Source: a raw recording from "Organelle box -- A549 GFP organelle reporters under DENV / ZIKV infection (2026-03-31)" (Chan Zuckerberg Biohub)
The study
Live A549 human lung adenocarcinoma cells, each well carrying one GFP-tagged organelle marker, were imaged in 3D every 6 h on a spinning-disk confocal in two uninfected wells, one Dengue-infected well and one Zika-infected well.

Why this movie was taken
It is one of nine fields from Zika well D2 with the TOMM20 marker, part of a systematic collection for comparing organelles across conditions; it was not chosen for what it shows. Left: GFP-TOMM20 (mitochondrial outer membrane), maximum projection that may not span the full cell depth, gamma 0.7, fixed contrast; the brightest parts can saturate. Right: label-free phase of the same field, one plane, reconstructed from brightfield. Scale 0.352 µm per pixel. Four frames, at 0, 6, 12 and 18 h after the first; filming began a few hours after virus was added (exact time and dose not given). No channel reports which cells are infected. Cells can move, divide or detach unseen between frames. Bleaching, drift and focus are uncorrected. Fields of one well may overlap and are not independent replicates.

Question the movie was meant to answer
Do the mitochondrial signal and the form or number of cells change over 18 h in a Zika-exposed well, and does any change differ from uninfected or Dengue wells?

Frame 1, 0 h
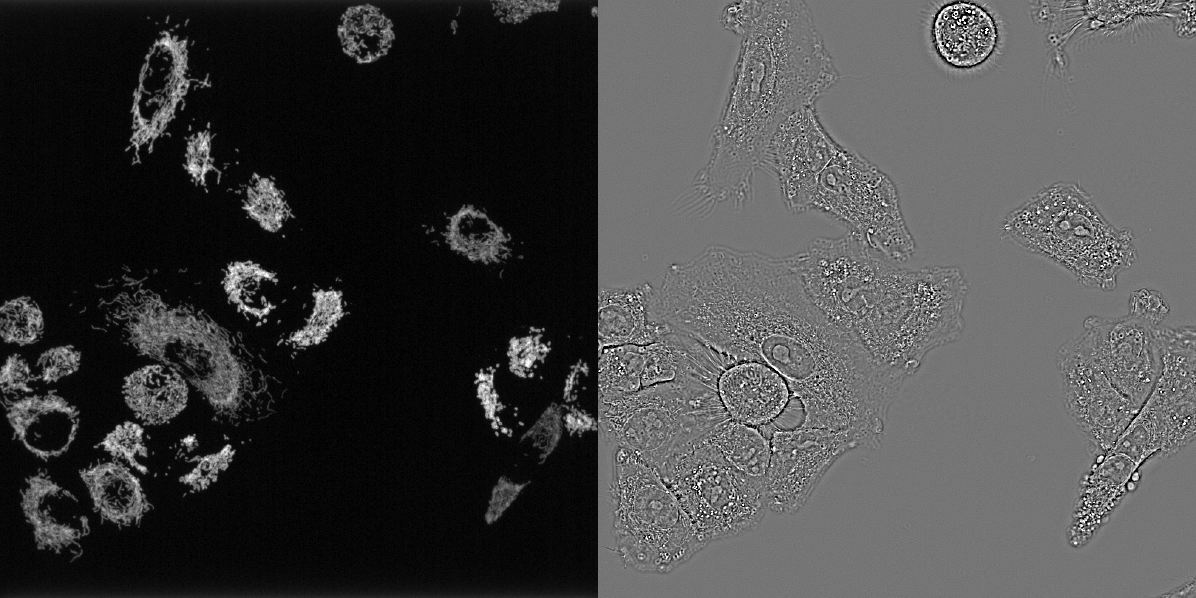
These A549 lung epithelial cells carry GFP on TOMM20, a receptor of the import complex in the mitochondrial outer membrane, so the signal shows where mitochondria lie and how they are shaped. Mitochondria constantly fuse, divide and travel along microtubules, and the balance sets whether a cell holds long threads or short pieces. Zika virus copies its RNA on remodelled ER membranes, which touch mitochondria; infection has been reported to fragment them in neural cells and to elongate them in Huh7 cells [PMC7785723]. The movie asks whether such changes, or cell loss, appear over 18 h.

A few hours after exposure, most cells are spread and attached in small islands, and their mitochondria already differ widely. One large, flat cell holds long, fine threads reaching outward from a dense zone around its nucleus, and an elongated cell in a neighbouring group has thicker threads, while smaller cells pack theirs into compact perinuclear crescents. In the smaller island some mitochondria look clumped, but two narrow, tapered cells there have a weak signal with fine threads partly resolved, so low reporter level is a simpler reading than stress. Two strikingly round cells, ringed by fine retraction fibres, have short mitochondria distributed throughout; they are probably in or near mitosis, although rounding before detachment is possible. Because infection is unmarked, this variety is the starting point, not evidence of a viral effect.

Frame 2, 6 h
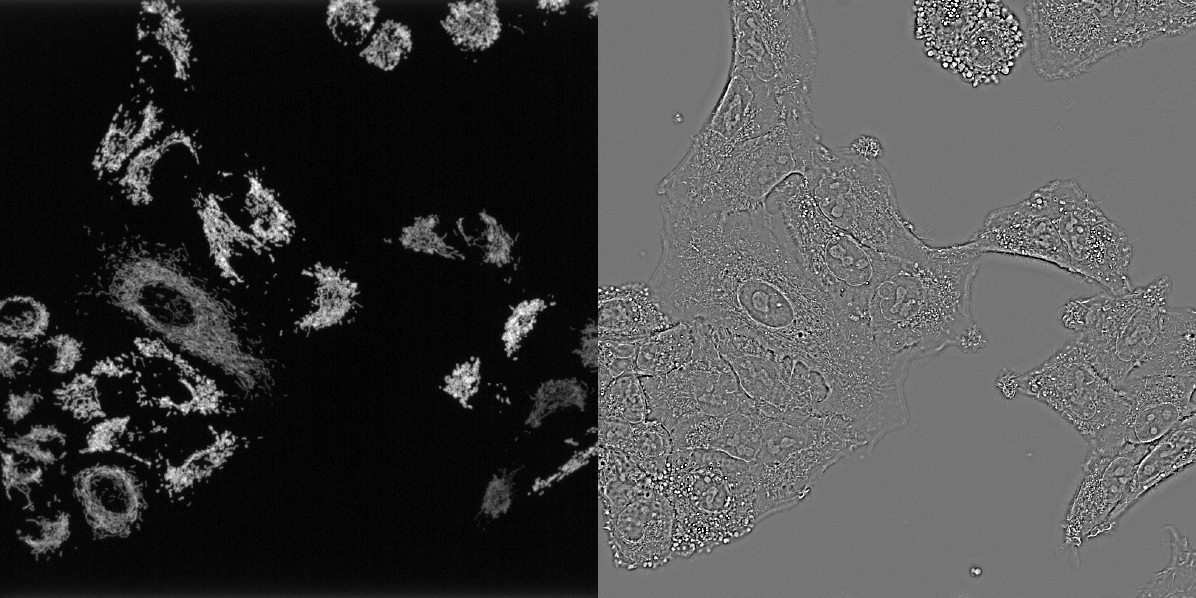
The cells are spreading into the gaps and probably dividing, while mitochondria in several of them become shorter and thicker. The cell-covered area rises by roughly a quarter, and the isolated cell has joined the main island through a thin bridge. The round cell beside the large flat cell is gone, and flat cells with scattered mitochondria occupy its place. The other round cell has given way to two mitochondrial masses within one beaded outline, and the formerly isolated cell's single perinuclear ring has become two clusters around two nuclei. These changes favour mitosis over detachment for the round cells, though no division was caught.

Around the large cell, many mitochondria are now stubby rods and small swollen or ring-like pieces, and the neighbouring group no longer shows the long threads one of its cells held. This suggests more fission or less fusion, or rounding up without fission, as depolarized mitochondria do elsewhere [PMC5762872]. The large cell keeps its fine threads, so the shift is cell-specific rather than simply loss of focus. Uneven infection could explain it, but so could recent division, oxidative stress or light exposure. The faint tapered cells remain attached. Beaded margins could mean blebbing or retraction, but uninfected cells in this experiment show them too, so they do not indicate viral injury.

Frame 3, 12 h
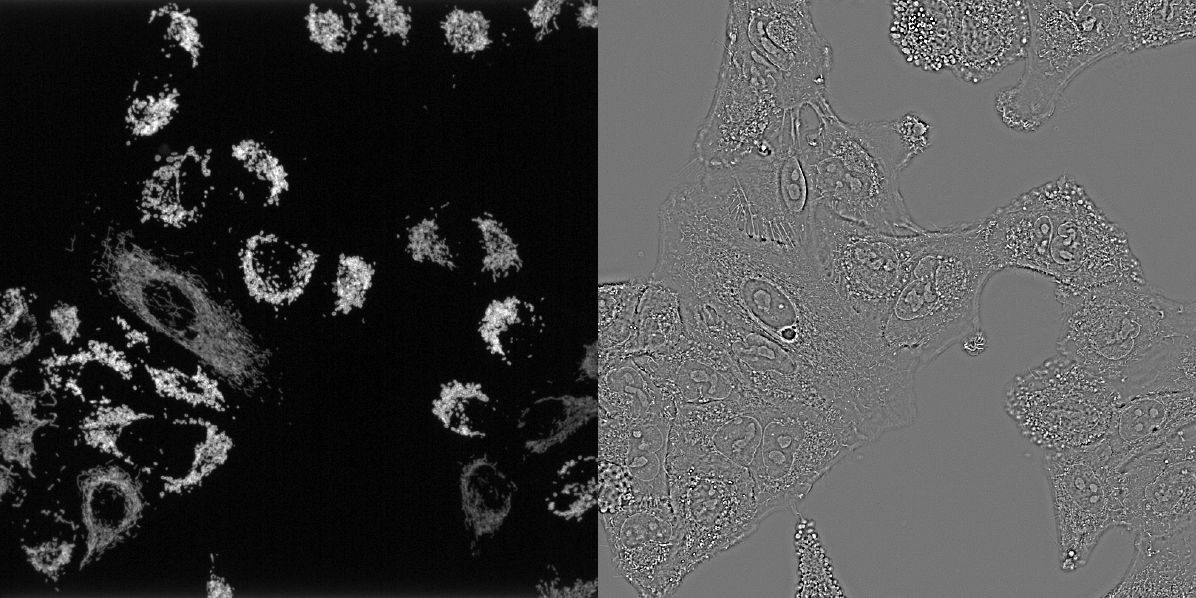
Mitochondria around the large cell are now more broken up or rounded, and many of their threads and rods have given way to separate beads and small rings. Among mitochondria lying apart from the crowd, those that are nearly round rise from about a third to two fifths. TOMM20 marks only the outer membrane, so a ring could be a swollen, round mitochondrion seen in outline or a thread curled into a doughnut. In cells that lose membrane potential, most fluorescent rings proved to be dented spheroids without a hole, formed without fission [PMC5762872]; nothing here reports potential. Several of these cells also gather their mitochondria into rings or crescents near the nucleus. The large cell keeps its threads, though a round vacuole or inclusion about 5 µm wide beside its nucleus coincides with a gap in them. Uneven infection remains plausible, but unproven.

The two faint cells of the smaller island have spread and now show clear threads around their nuclei, so a weak signal does not mean damaged mitochondria. In the cell that gained two nuclei, no boundary is evident between them, so it may be binucleate rather than two daughters. The two islands have met through it, and other cells have entered at the edge of the field, so a larger cell count need not come from division alone. Most cells remain attached.

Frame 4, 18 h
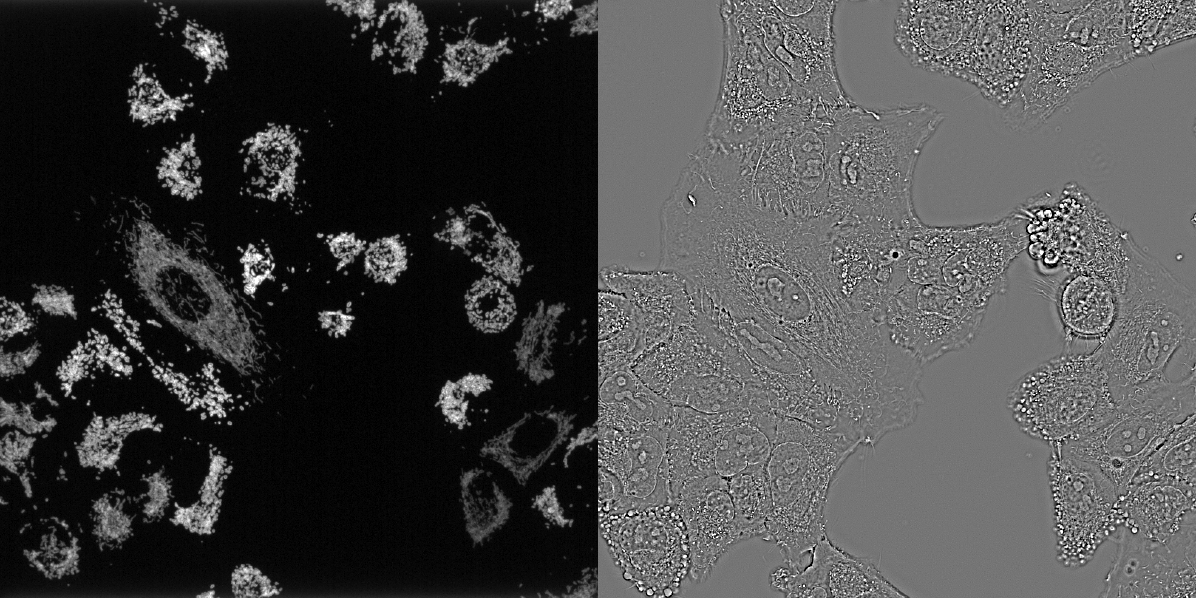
The islands keep filling in, probably with further divisions, and fragmented mitochondria still sit beside threaded ones. Next to the large cell, two mitochondrial masses have become four compact ones, but at least three nuclei of uneven size crowd beneath them without clear boundaries, so multinucleation rivals division there. A threaded ring cell elsewhere in the island is replaced by two smaller, dim clusters around two nuclei, which fits division better. A rounded cell at the junction of the islands, its mitochondria ringing a clear centre, is probably in mitosis. Beside it, a compact body about 20 µm across and covered in large blebs occupies the place of one partner of the two-nucleus cell, while the rest stays flat. This suggests two separate cells, one the clearest candidate for injury, but death is unproven.

Beads and small rings persist in the neighbour along the large cell's flank, while that cell keeps its threads; its juxtanuclear vacuole is gone and threads fill the gap, so that disturbance was transient. Threads here are clearest in cells with weak TOMM20 signal and fragments in bright ones, so reporter level could contribute; yet uninfected cells in this experiment can be bright and threaded. Nearly round pieces are now almost half of the isolated mitochondria, a level within the range of uninfected fields at this time. Most cells remain attached.

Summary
A549 cells balance mitochondrial fusion against fission, and TOMM20 in the outer membrane shows the resulting shape. At 0 h, a few hours after Zika exposure, that balance already differed between cells: some held long threads, others compact perinuclear crescents, and round cells had short mitochondria throughout. By 6 h, the round cells had probably divided, islands were spreading together, and several neighbours of the large flat cell contained stubby rods and ring-like pieces. By 12 h, many of these were separate beads or small rings, while the large cell kept its threads beside a brief juxtanuclear vacuole, and two faint cells spread and showed clear threads. By 18 h, the vacuole was gone, smaller mitochondrial masses suggested division or multinucleation, one cell was probably in mitosis, and a blebbed body stood where one partner of a two-nucleus cell had been.

The islands thus grew while short, rounded mitochondria became common but never universal, without widespread cell loss.

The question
This movie answers the question partly. Among mitochondria lying apart from the crowd, nearly round ones rose from about 30% to 47% over 18 h, and median length-to-width ratio fell from 1.8 to 1.5; crowded perinuclear mitochondria could not be scored. By eye, cells rose from about two dozen to over thirty, including those cut by the edge; probable division contributed, but so did arrivals. Most cells stayed spread and attached. Total TOMM20 signal rose by about 45%, but brightness per mitochondrial area stayed nearly steady, so the rise mainly reflects more mitochondrial area. Projection, bleaching and focus limit this.

Comparison gives a hint, not an answer. A second Zika field rounded similarly (31% to 45%). Three uninfected fields changed less clearly, but one ended at 54%; a Dengue field began at 46% and stayed there. Total signal rose by 44 to 60% in the uninfected fields. No Zika-specific endpoint is shown: infection is unmarked, fields are few, pieces within a cell are not independent, and light, crowding, cell cycle or reporter could contribute.

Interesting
1. In this field threads are clearest in dim cells and fragments in bright ones. Reporter load may contribute, although compact mitochondria also look brighter in projection, and some uninfected cells are both bright and threaded, so brightness alone does not fragment them. Moderate confidence in the pattern, low in the cause. Test: measure form against integrated GFP in uninfected cells, then stain viral antigen and endogenous TOMM20.

2. The large flat cell shows no sign of division, keeps its threads for 18 h and loses its vacuole. It may be senescent or polyploid, since senescent-like heart cells have elongated mitochondria [PMC5671746]; it may also simply be uninfected, and large flat threaded cells occur in uninfected wells. Low confidence. Test: senescence-associated β-galactosidase, DNA content, viral antigen and imaging every few minutes.

3. The cell group that replaced the second round cell keeps a beaded margin from 6 to 18 h without detaching. Uninfected islands carry similar margins already at 0 h, so this is probably ordinary A549 behaviour, such as sustained blebbing or accumulated vesicles or lipid droplets, rather than viral death. Moderate confidence that it persists, low in its nature. Test: membrane and lipid dyes, annexin V, a death dye and viral antigen, with uninfected controls.

